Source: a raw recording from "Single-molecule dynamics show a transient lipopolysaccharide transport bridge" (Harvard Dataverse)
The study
The authors film single dye-labelled subunits (LptA, B, C, D or E) of the machine that carries LPS from the inner to the outer membrane, in bacteria (inferred to be live Escherichia coli), under several genetic and drug conditions.

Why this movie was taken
It is one of many recordings in an arabinose series (labels 0, 1, 5, 15, 30; concentrations unknown). These cells carry inducible LptC(G153R), a mutant with disrupted binding to LptA, induced at label 1. Yellow to white: labelled LptC, the inner-membrane-anchored subunit (tag and dye unknown), by TIRF, which lights only the cell side next to the coverslip. Blue: cell bodies from one inverted phase-contrast still taken about 20 s earlier and repeated in every frame; it cannot show change and may be offset. 150 frames, 0.10 s apart, 0 to 15.2 s, the start of a 51 s recording; no stimulus recorded. Spot-rich 30.7 µm crop, 0.080 µm per pixel, smoothed, background subtracted, fixed contrast, no bleach or drift correction. Spots can vanish by bleaching, blinking or leaving the lit zone; some may be dye on the glass. Brightness and spot counts are not comparable between movies.

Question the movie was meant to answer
How do individual LptC spots move or stay put in cells expressing LptC(G153R) at this dose, and how long do they remain visible?

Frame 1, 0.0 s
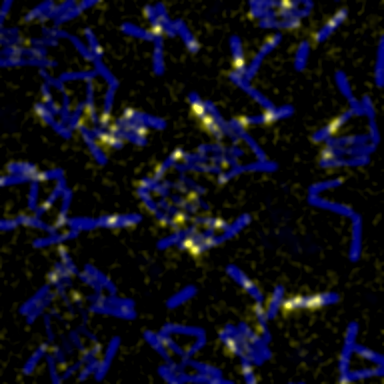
LPS, made at the inner membrane, is carried to the outer membrane of these probably E. coli cells by the Lpt machine. From other work, the ABC transporter LptB2FG uses ATP to extract LPS and pass it to LptC, which is held in the inner membrane by a single helix. LptC's periplasmic domain docks onto LptA, which forms a bridge to LptD/E in the outer membrane. An LptC built into a complete bridge should be tethered at both ends and nearly still, whereas one without LptA should drift in the inner membrane, alone or with LptB2FG. G153R weakens the LptC–LptA joint, so the movie tests whether LptC still stays put. The background does not say whether the dye sits on the mutant itself or on a normal copy competing with it.

At the start, labelled LptC appears as discrete spots over many cells. It is uneven: a few rods carry rows of bright spots joined by haze, while others show almost none, probably reflecting differences in labelling, expression or contact with the lit zone. The brightest spots may hold several molecules, and spots beside cells may be dye on glass or phase-image offset. One frame cannot separate tethered from drifting LptC.

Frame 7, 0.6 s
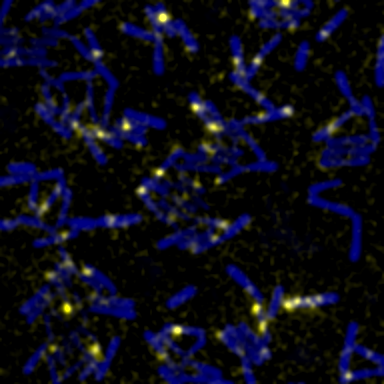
LptC shows two behaviours here: many bright spots keep their place from frame to frame, while others shift or come and go within tenths of a second. In the long rod left of the central cell cluster, one LptC stays within about 0.25 µm of a single site from 0.0 to 0.5 s and dims there at 0.6 s. A second, about 1.7 µm nearer the pole, is lit from 0.1 to 0.4 s and then gives way to fainter signal closer to the first. The first behaves like a held molecule that flickers. The second could be LptC drifting in the inner membrane without a bridge to the outer membrane, although blinking prevents sure tracking.

Other LptC spots hold still. One at the upper edge of the central cluster keeps its place from 0.1 to 0.6 s. In the bright rod above it, one spot stays put while its neighbour shifts slightly along the cell. These could be LptC still docked on LptA, but slow LptB2FGC complexes or several molecules at one site are possible.

The mixture fits partial loss of bridges under G153R, but this movie alone cannot assign it to the mutant. Half a second is too short to measure dwell times.

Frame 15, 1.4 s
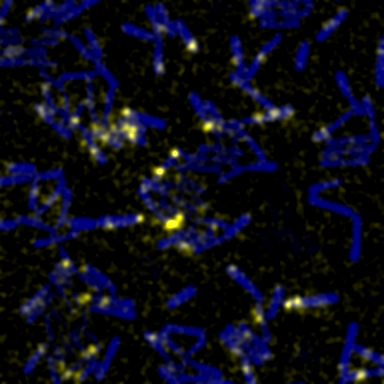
LptC stays divided between held and mobile molecules, and some held sites have now lasted longer than free drift would readily allow. The spot on the upper edge of the central cluster keeps its place to within about 0.2 µm for the full 0.8 s, while a second, about 2 µm away near the other end of that rod, dims, recovers and wanders within about 0.5 µm. The first suits LptC still docked to LptA bridges, although slow complexes or dye stuck on the glass could look the same.

In the long rod, LptC brightens from 0.8 to 1.1 s and then dims, staying within about 0.5 µm of the same place, so blinking or changing occupancy of a held site fits better than free drift. A separate spot appears at that rod's pole by 1.4 s.

Elsewhere LptC signal rearranges quickly. In the upper-left cluster a few spots become a patchwork, and an intense multi-lobed patch appears below the central cluster by 1.3 s. The patch is probably several molecules or a moving aggregate, rather than one newly docked LptC.

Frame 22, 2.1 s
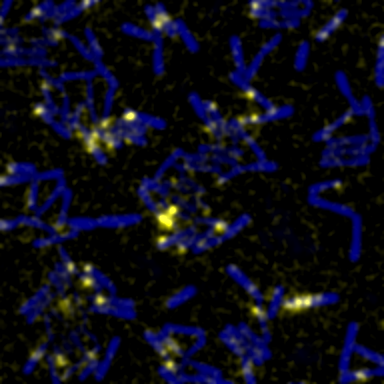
Two long-held LptC sites go dark in this interval, giving the first visible endpoints. On the upper edge of the central cluster, the lower spot fades by 1.6 s. The upper one dims, recovers at 1.8 s, and is lost by 2.0 s. Neither clearly moves away, so bleaching or blinking explains the losses at least as well as release from LptA followed by fast drift. These visible times are therefore minimum dwell times, not undocking rates.

In the long rod, LptC brightens at one mid-cell site from 1.5 to 1.6 s and is gone by 1.9 s. The polar spot disappears as this site brightens, but a 2 µm jump in 0.1 s is too fast for a membrane protein, so these are probably different molecules.

Mobility is also present: one LptC in the lower cluster creeps roughly 0.4 µm between 1.6 and 2.1 s, too far for a rigidly fixed site. In the bright lower-right rod, signal spreads from one end over more than half the cell, probably several molecules moving or newly lit.

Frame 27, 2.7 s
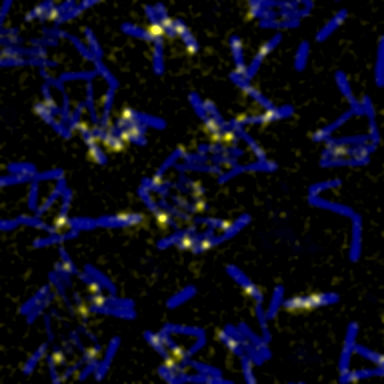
LptC again shows held and mobile behaviour, and the intense patch below the central cluster now separates into both parts. Its flanking lobes shift or fade by 2.6 s, leaving one compact spot that has kept its place throughout this interval. My moving-aggregate suggestion is therefore weaker: several LptC molecules around one persistent site fit better. That site could be LptC docked in a bridge, a slow complex or dye on glass.

In the long rod, LptC appears near the right-hand end at 2.2 s and makes shifts of roughly 0.3 µm, reasonable for drift in the inner membrane. Signal then reaches the pole at 2.6 s and extends back from it at 2.7 s. That roughly 1 µm jump is probably more than one molecule.

New LptC sites also become held: in the top cluster, one stays at the cell junction from 2.3 to 2.7 s. Capture by LptA is possible, but no spot is clearly seen drifting in and stopping.

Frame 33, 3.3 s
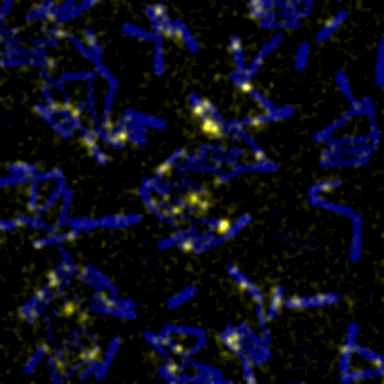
LptC sites held over earlier intervals now end, while others turn over. At the top-cluster junction, the LptC seen from 2.3 s dims at 2.9 s and is lost by 3.0 s, a visible life of about 0.6 s. A spot at the left edge of the central ring of cells fades in place and is gone by 3.2 s. Neither visibly drifts off, so bleaching or blinking rivals undocking from LptA. In contrast, LptC on the lowest rod of this group flickers in brightness but holds position throughout, while its neighbour disappears.

In the rod on the ring's upper left, LptC is smeared lengthwise at 3.0 s, compact at 3.1–3.2 s and smeared again at 3.3 s. This suits drift in the inner membrane with a brief pause, perhaps transient capture, although several molecules could mimic it.

Near the right end of the lower group, LptC goes dark by 2.9 s, then a bright spot returns within about 0.4 µm at 3.2–3.3 s. Blinking or new occupancy could explain this, so disappearance alone does not prove release.

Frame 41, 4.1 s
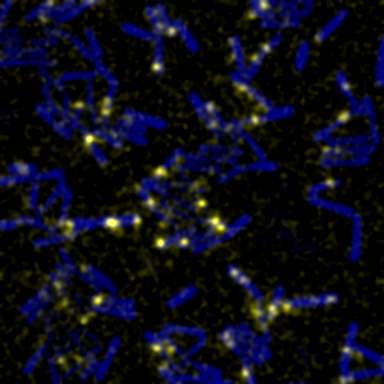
LptC on the central ring's upper-left rod goes from smeared to held, but no single molecule can be followed into the stop. The only clear spot at 3.4 s lies about 0.8 µm from where a brighter one appears at 3.5 s, and at 3.5 and 3.7 s both are lit together. From 3.8 s only the brighter remains, holding within about 0.4 µm to 4.1 s. Capture of a drifting LptC by LptA is possible, but two molecules, one going dark, fit as well.

In the long rod, LptC is bright at one place from 3.4 to 3.8 s, then resolves at 3.9 s into two spots about 0.7 µm apart, with a third at the pole at 4.0 s. Several LptC therefore share this end of the cell, and the innermost lies about 0.6 µm farther back at 4.1 s, so it is not rigidly anchored.

In the bright lower-right rod, one LptC site lit since the start goes dark after 3.8 s, having stayed within about 0.2 µm apart from brief dimming. On the lowest group's left rod, LptC goes dark mid-cell at 3.6 s as another spot lights at the pole and persists; the mid-cell site relights at 4.1 s, about 2 µm away, too far for one jump. In the bright rod above the ring, the strongest LptC signal weakens by 3.8 s, is bright again within 0.4 µm at 3.9 s and is gone by 4.2 s, so blinking, bleaching and undocking all remain possible.

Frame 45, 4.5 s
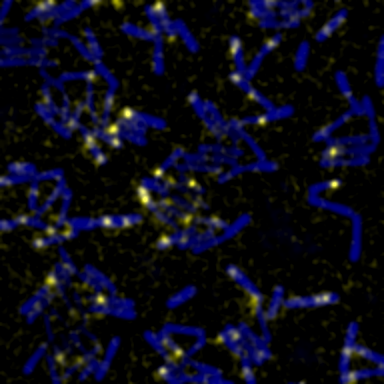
LptC now occupies three sites near the end of the long rod, which argues against one molecule stepping between them. The main spot slips back about 0.4 µm from 4.2 to 4.4 s, then pauses, as slow drift in the inner membrane would do. The polar signal is clear to 4.2 s and still faintly lit at 4.3 and 4.4 s, while a spot about 0.8 µm inward is faint at 4.2 s and bright at 4.3 s. Because both are lit together, the apparent inward step is better read as one LptC dimming while another brightens.

On the ring's upper-left rod, the held LptC is still there at 4.5 s, having stayed within about 0.5 µm since 3.6 s. This strengthens the case for a held molecule, but not for LptA capture over confinement near the cell end. At the ring's left edge, two LptC spots about 1.4 µm apart at 4.4 s are half as far apart at 4.5 s, suggesting at least one drifts.

Elsewhere, LptC at the cluster end of a short rod below the upper-left cluster is bright until 4.3 s, then dims but stays lit, while another lights about 2 µm away at the opposite end at 4.4 s. Both are visible together, so these are two molecules or two sites rather than one jump.

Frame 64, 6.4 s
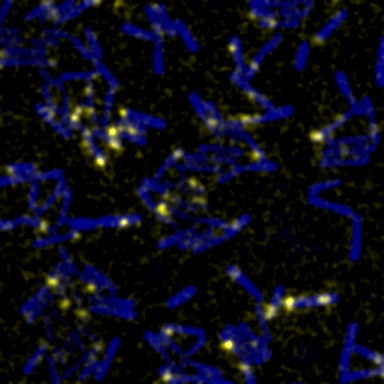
LptC in the long rod wanders slowly at one site while a second comes and goes nearer the pole. The inner spot shifts about 1.3 µm toward the pole between 4.5 and 6.4 s, with dark moments at 5.3 and 6.2 s, which suits drift in the inner membrane. The other is lit at about 4.9–5.2 s and 5.7–6.1 s, between 0.7 and 1.6 µm away. When only one spot shows, the other has usually gone dark; they are not seen to merge. Blinking and swapped identities remain possible across the gaps.

Other LptC stays put. The tightest hold is in the upper-left cluster, where one bright site keeps within about 0.2 µm from 5.3 to 6.4 s. In the short rod below it, the spot lit at one end by 4.5 s persists to 6.4 s, though it wanders about 0.4 µm and is nearly dark at 5.2 s. Docking on LptA would hold LptC this way, but polar confinement or successive molecules could too. On one arm of the V-shaped pair of rods above the ring, a new LptC lights by 6.1–6.3 s.

The held LptC on the ring's upper-left rod is gone by 4.7 s, giving a visible stay of about 1 s. In the bright lower-right rod, sites near both ends are lit together from 5.8 to 6.4 s and only their relative brightness changes, so several LptC are present rather than one shuttling.

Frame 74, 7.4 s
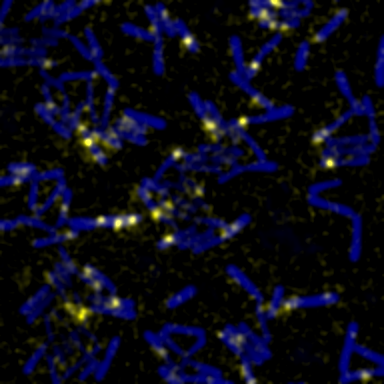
The long rod now shows at least three LptC molecules. Its single spot fades after 6.6 s and is faint and smeared at 6.9 s. Two bright spots about 0.6 µm apart appear at 7.0 s, more light at 7.2 s, and by 7.4 s three lie 1.1–1.4 µm apart. LptC spreading through the inner membrane would do this, but some molecules have probably just lit up.

In the short rod below the upper-left cluster, the far-end LptC stays until 7.3 s, a visible stay of about 2.9 s if it is one molecule. The end nearer the cluster lights at 6.9 s while the first is still present, and by 7.4 s it is the brighter. The two are seen together, so this is an exchange in brightness between separate LptC, not travel along the rod. In the cluster itself, the tightly held site dims at 6.8 s and is dark at 6.9 s without moving away first.

On the V-shaped pair above the ring, the newly lit LptC holds its place throughout, as a bridged molecule should, though a single spot cannot show what holds it. At the upper pole of the ring's upper-left rod, LptC dims by 7.2 s and relights in place, favouring blinking or re-occupancy. In the bright lower-right rod, one site peaks at 6.6–6.7 s then fades without moving, so bleaching again rivals release.

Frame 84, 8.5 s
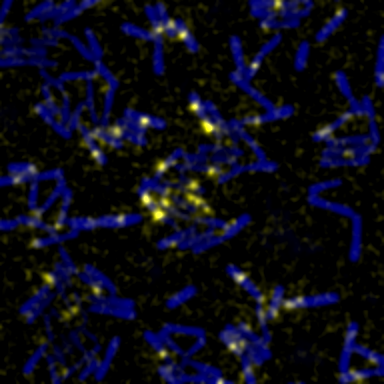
Drifting LptC appears to settle in one cell while LptC is lost from another. In the bright rod above the central ring, signal spread over several weak spots from 7.7 to 8.0 s becomes two compact spots about 2 µm apart at 8.1 s, and both hold to 8.5 s. LptA capture would do this, but the molecules that stopped cannot be traced back, and 0.4 s is short.

The long rod goes from three LptC spots to two by 7.7 s and one by 8.0 s. One held until 7.9 s before vanishing; the survivor stays within about 0.5 µm, wandering slightly. Bleaching explains these losses as well as undocking.

On the ring's upper-left rod, a second LptC lights about 1.7 µm from the polar one by 8.0 s. Both coexist until 8.3 s, then the polar spot is lost as the other shifts toward it. Along the ring's right side, haze at 8.2 s resolves into several spots, probably several LptC molecules slowing or newly lit.

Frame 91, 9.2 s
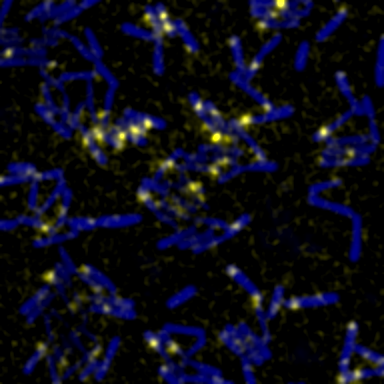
LptC's apparent settling in the bright rod above the central ring proves brief, and the site is soon filled again. The lower spot weakens at 8.6 s as a spot lights about 0.6 µm farther along, reaches nearly 1 µm by 8.8 s and holds there to 9.2 s. That path suits LptC drifting off and stopping again. The vacated place is bright again from 8.9 to 9.1 s while the new spot is still lit, so at least two LptC are involved and the identity of the mover is uncertain. The upper spot lasts but weakens and wanders slightly.

At the ring's left edge, held and mobile LptC lie about 1 µm apart: one stays nearly in place from 8.6 to 9.0 s, while its neighbour shifts roughly 0.7 µm from 8.5 to 8.8 s and then vanishes. That movement suits unbridged LptC drifting in the inner membrane.

The long rod's remaining LptC holds until 8.8 s, goes dark, and shows briefly in the same place at 9.1 s, which favours blinking or re-occupancy over lasting loss. In the upper-left cluster, more LptC sites light around one long-lasting spot, probably molecules slowing or entering the lit zone.

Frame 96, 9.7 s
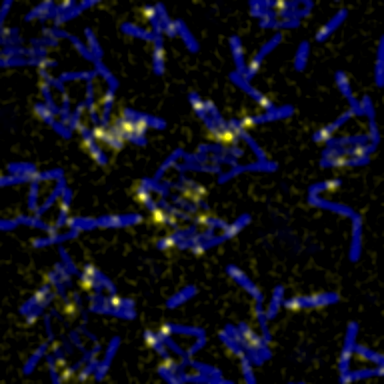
LptC flickers in place at some sites and moves between brief stops at others. In the long rod, faint signal at 9.3 s sharpens at 9.4 s into a spot that stays within about 0.3 µm until 9.6 s and weakens in the same place by 9.7 s. Total signal there falls along with the peak, so dimming of a held LptC fits better than release and spreading, although a smaller smear remains.

The bright LptC below the rod above the ring moves: it dims at 9.4–9.5 s while edging outward about 0.3 µm, is bright again at 9.6 s, and lies nearly 1 µm from its start by 9.7 s. This stepwise path suits release, drift in the inner membrane and another stop, as a weakened LptA joint might give, though replacement by a second molecule is possible.

At the ring's left edge, LptC fades after 9.2 s and relights almost in place by 9.7 s, favouring blinking or re-occupancy. About 2 µm below it, a new bright site holds from 9.5 s. The ring's upper-left rod loses its LptC by 9.6 s with little movement, so bleaching remains a rival to undocking.

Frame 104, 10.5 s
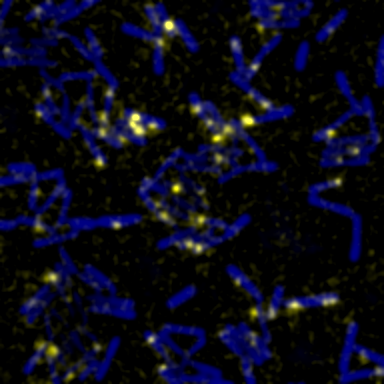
Inside the ring, LptC now gives a candidate for drifting in and slowing. A faint spot creeps about 0.7 µm inward between 9.7 and 10.1 s, brightens, and then stays within roughly 0.3 µm to 10.5 s, while other signal remains where the haze was. LptA capture is possible, but so is chance slowing or a second molecule lighting up.

The steadiest LptC is on one arm of the V-shaped pair above the ring: lit since 6.3 s, it still keeps within about 0.2 µm of one place, a visible stay of over 4 s. It lies on a cell, so LptC docked in a bridge is a reasonable reading, but dye stuck beneath the cell is not excluded. On the ring's left edge, the lower site seen from 9.5 s is still lit at 10.5 s, dimmer and about 0.5 µm along the cell, so slow drift or a change of molecule fits better than a rigid bridge.

In the long rod, LptC brightens at 10.0 s, is dark at 10.2 s and relights within about 0.2 µm at 10.3–10.4 s, favouring blinking or re-occupancy over undocking. Beside the rod above the ring, one bright LptC holds throughout; its neighbour, newly stopped at 9.7 s, fades nearly in place after 10.1 s, so bleaching still rivals release.

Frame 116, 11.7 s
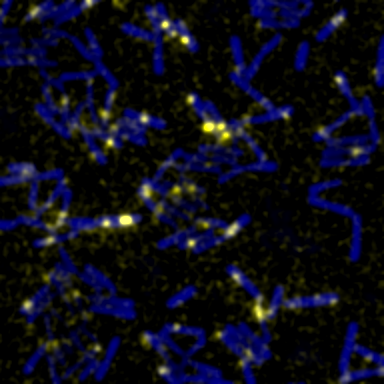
LptC again mixes held sites with slow wandering, and its longest-held molecule now ends. On the V-shaped pair above the ring, the LptC lit since 6.3 s drops to background in one step after 10.6 s, without first moving. Its visible life is about 4.4 s, and the single step fits one molecule bleaching, although fast undocking would look alike.

In the long rod, one LptC site stays within roughly 0.7 µm from 10.5 to 11.7 s, dims at 10.9 s and recovers, and becomes far brighter at 11.7 s, so probably a second molecule joined it. Another, about 2.7 µm farther back, holds within 0.2 µm from 10.9 to 11.6 s, and three spots are lit at 11.5 s.

At the ring's lower right, LptC creeps about 0.8 µm from 10.5 to 11.1 s, then slows, nearly darkens at 11.4 s and relights close by. Slow drift of LptC or an LptB2FGC complex, then a pause, fits; LptA capture is only one possible cause. Just above, another LptC holds within about 0.3 µm from 10.9 to 11.5 s, then is lost without visible travel.

Inside the ring, the LptC stopped earlier is dark from 11.0 s, then relights almost there at 11.4–11.5 s, so blinking or re-occupancy fits. Where the upper-left rod meets the ring's left edge, LptC lit by 11.1 s slides about 0.5 µm by 11.5 s and lies farther down the edge by 11.7 s, suiting drift.

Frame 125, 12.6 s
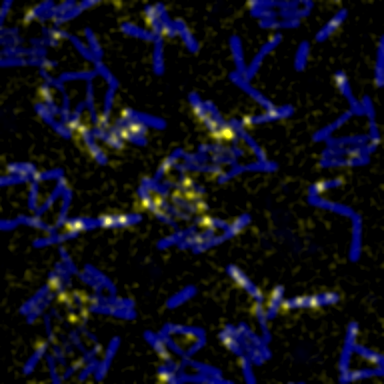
LptC again combines slow wandering with held sites. In the long rod, the bright patch of 11.7 s resolves at 11.8 s into two spots roughly 0.5 µm apart, supporting the idea that a second molecule had joined. By 12.0 s the brightest signal lies about 1.5 µm farther back, but LptC was already lit near there at 11.7–11.9 s, so no fast journey is needed: the polar pair dims as the other site brightens. That site then wanders within about 0.8 µm to 12.6 s, when another is bright 2.5 µm behind it.

Where the ring meets the group below, LptC holds within about 0.4 µm, dims at 12.4 s and is bright again at 12.6 s, so blinking or re-occupancy fits better than lasting undocking. Inside the ring, one LptC holds within about 0.5 µm from 12.0 s, while a second spot beside it at 12.5 s lies farther off at 12.6 s. Two molecules separating by slow drift would do this, though new labelling could too.

Beside the rod above the ring, the brightest LptC stays until 12.3 s, then weakens and smears. Another about 1.5 µm away is already bright at 12.3 s and holds to 12.6 s. Release from LptA is possible, but bleaching of one molecule beside a newly lit one would look alike.

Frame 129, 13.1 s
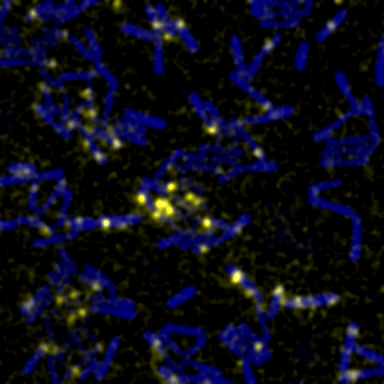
LptC gathers at the ring's left edge while sites nearby hold, wander or go dark. One compact spot and elongated haze there at 12.8 s become at least three close spots at 12.9 s, then a bright patch lasting to 13.1 s. Several LptC drifting in the inner membrane and slowing together would do this, though new labelling is as likely. Beside the patch, another LptC creeps about 0.5 µm outward, too far for a rigid bridge.

Where the ring meets the group below, LptC holds within about 0.2 µm, dimming at 13.0 s and recovering, so this site is tightly held but blinking or re-occupied. Just below it, LptC seen from 12.8 s shifts up to 0.5 µm, then vanishes by 13.1 s; a second spot was already lit about 1.2 µm away, so no jump is needed.

In the long rod, one LptC stays put while its neighbour shifts roughly 0.3 µm each way, then is lost. Above the ring, the brightest LptC goes dark after 12.8 s without visible travel, so bleaching still rivals undocking.

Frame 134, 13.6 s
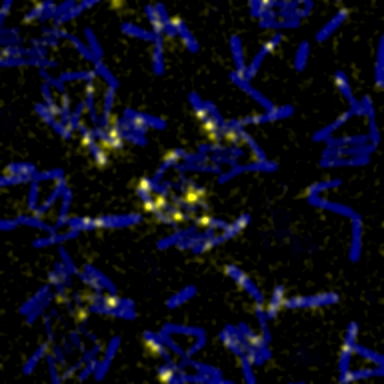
LptC spreads out at the ring's left edge. The bright patch resolves by 13.2 s into two spots over 1 µm apart, supporting several molecules gathered there. One wanders within about 0.4 µm, while the other creeps roughly 0.6 µm outward by 13.6 s, suiting slow drift in the inner membrane rather than a rigid bridge. Near the pole above, another LptC lights by 13.3 s and stays to 13.6 s. Farther along, LptC that is compact at 13.2–13.4 s smears afterward, suggesting a brief hold then release, though a second molecule could mimic it.

Where the ring meets the lower group, LptC signal lies about 0.9 µm lower at 13.2 s, is nearly dark until 13.4 s, then relights at its original place. Re-occupancy or blinking remains likely, but continuous tight holding is less secure.

The long rod's main LptC holds within 0.2 µm until 13.4 s, then vanishes. At the pole of a rod below the lower group, LptC fades in place, so bleaching still rivals undocking.

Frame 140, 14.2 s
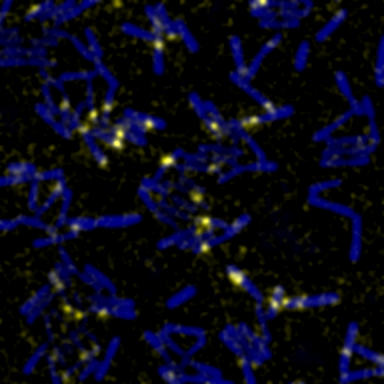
LptC disappears along the ring's left edge while sites elsewhere stay occupied. Three spots there hold within about 0.5 µm until 13.8 s, then become mostly haze at 13.9 s and are nearly gone by 14.2 s. No outward journey is visible, so bleaching, faster drift or leaving the lit zone rival release from LptA. On the upper-left rod, about 1 µm short of its pole, LptC stays lit throughout but wanders over about 0.6 µm, more than a rigid bridge would readily allow.

Where the ring meets the lower group, LptC dims at 13.7 and 13.9 s but relights almost in place, supporting blinking or re-occupancy. Its neighbour creeps roughly 0.5 µm toward it by 14.1 s, then is lost, suggesting slow membrane drift.

In the long rod, one LptC shifts about 0.7 µm by 13.9 s, then pauses and weakens, while the other is lost. Below the lower group, signal returns far brighter near the rod's pole at 13.9 s, so the earlier fading there was not lasting loss; several molecules probably gather or newly light up.

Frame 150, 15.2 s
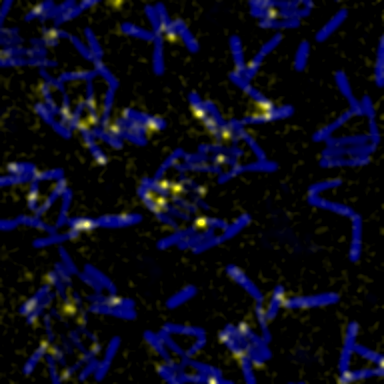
LptC refills the central ring, so its near-absence at 14.2 s was not simply exhaustion by bleaching. New labelling, or molecules slowing or entering the lit zone, supplied several spots by 15.0 s. One at the left edge holds within about 0.2 µm from 14.7 to 15.2 s, while LptC inside the ring stays put from 14.4 to 14.7 s, then creeps roughly 1.2 µm toward that edge in small steps. This suits release into slow inner-membrane drift. A fainter spot lights near the vacated place at 15.0 s, so crossing molecules could mimic it.

Where the ring meets the lower group, LptC dims at 14.9 s and relights nearby, while one below creeps about 0.8 µm and fades. The upper-left rod's LptC is lost in place by 14.9 s, so bleaching remains possible.

The long rod's LptC stays within 0.6 µm from 14.4 to 15.1 s, then weakens sharply. A patch about 3 µm away is already lit at 15.1 s beside it, so these are different molecules. LptC remains partly held and partly mobile, but its dwell times are only lower limits.

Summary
LptB2FG extracts LPS from the inner membrane and passes it through LptC to LptA and LptD/E. An LptC docked in this bridge should be held, whereas an unbridged LptC can drift in the inner membrane; another inner-membrane protein, TolA, is slowed in this way when linked to the outer membrane [PMC5852019]. G153R weakens the LptC–LptA joint. Throughout the movie, labelled LptC was a mixture of both behaviours. The steadiest LptC, on one arm of the V-shaped pair above the ring, kept within about 0.2 µm from 6.3 to 10.6 s and vanished in one step. A site in the bright lower-right rod held as tightly from 0.0 to 3.8 s. Others crept 0.4–1.3 µm over tenths of a second to seconds. Many held spots ended in place, and several relit there, favouring blinking or re-occupancy. Several apparent jumps of 1–2 µm were separate LptC lit at the same time. Total signal fell only about a tenth, and the number of visible spots stayed near 50 per frame, so the labelled pool was not exhausted. No trend towards more held or more mobile LptC was evident.

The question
The movie answers this partly. LptC(G153R)-expressing cells contain both held and mobile LptC. After allowing for chance overlap, about 60% of isolated spots have a spot within 0.4 µm 0.1 s later, about 20% after 0.5 s and 8% after 1.2 s; a few last about 4 s. The clearest hold is at 6.3–10.6 s, and the clearest movement is the creep inside the ring at 14.7–15.2 s. Drift followed by a stop is suggested inside the ring at 9.7–10.5 s but not proved. These are visible times, not undocking rates, because bleaching, blinking and crossing molecules interfere. Two uninduced recordings contain the same mixture, so it cannot be assigned to G153R. Their isolated spots persisted slightly more often, 26–29% after 0.5 s against 20–24% in four induced recordings at doses 1 and 5. That direction suits a weakened joint, but the recordings are few and their labelling differs. It is also unknown which LptC is labelled.

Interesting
1. One place in the rod above the ring holds LptC in about half of all frames, against about a tenth of frames 0.6 µm away on either side along the rod. It is lit at about 0.1–1.7, 2.7–3.8, 8.1–9.1 and 11.2–12.4 s, with dark gaps. LptC may return to favoured places, such as clustered Lpt machines; overlapping cells or closeness to the glass could mimic this. Confidence is high for recurrence, low for cause. Two-colour imaging with LptD or LptA would test it.

2. Some rods, including the isolated one below the central groups, show no bright LptC spot in any frame, while neighbours light repeatedly. Labelling, expression or contact with the lit zone may differ between cells. Confidence is high for the difference, low for cause. Total-LptC staining with whole-cell imaging would test it.

3. Near-dark areas refill, as in the ring at 14.2–15.2 s, while the overall number of spots stays level. A fast-moving or out-of-zone LptC pool may supply held sites, though blinking could also do it. Confidence is moderate for refilling, low for cause. Shorter exposures, and bleaching the lit zone then watching recovery in live and fixed cells, would test it.

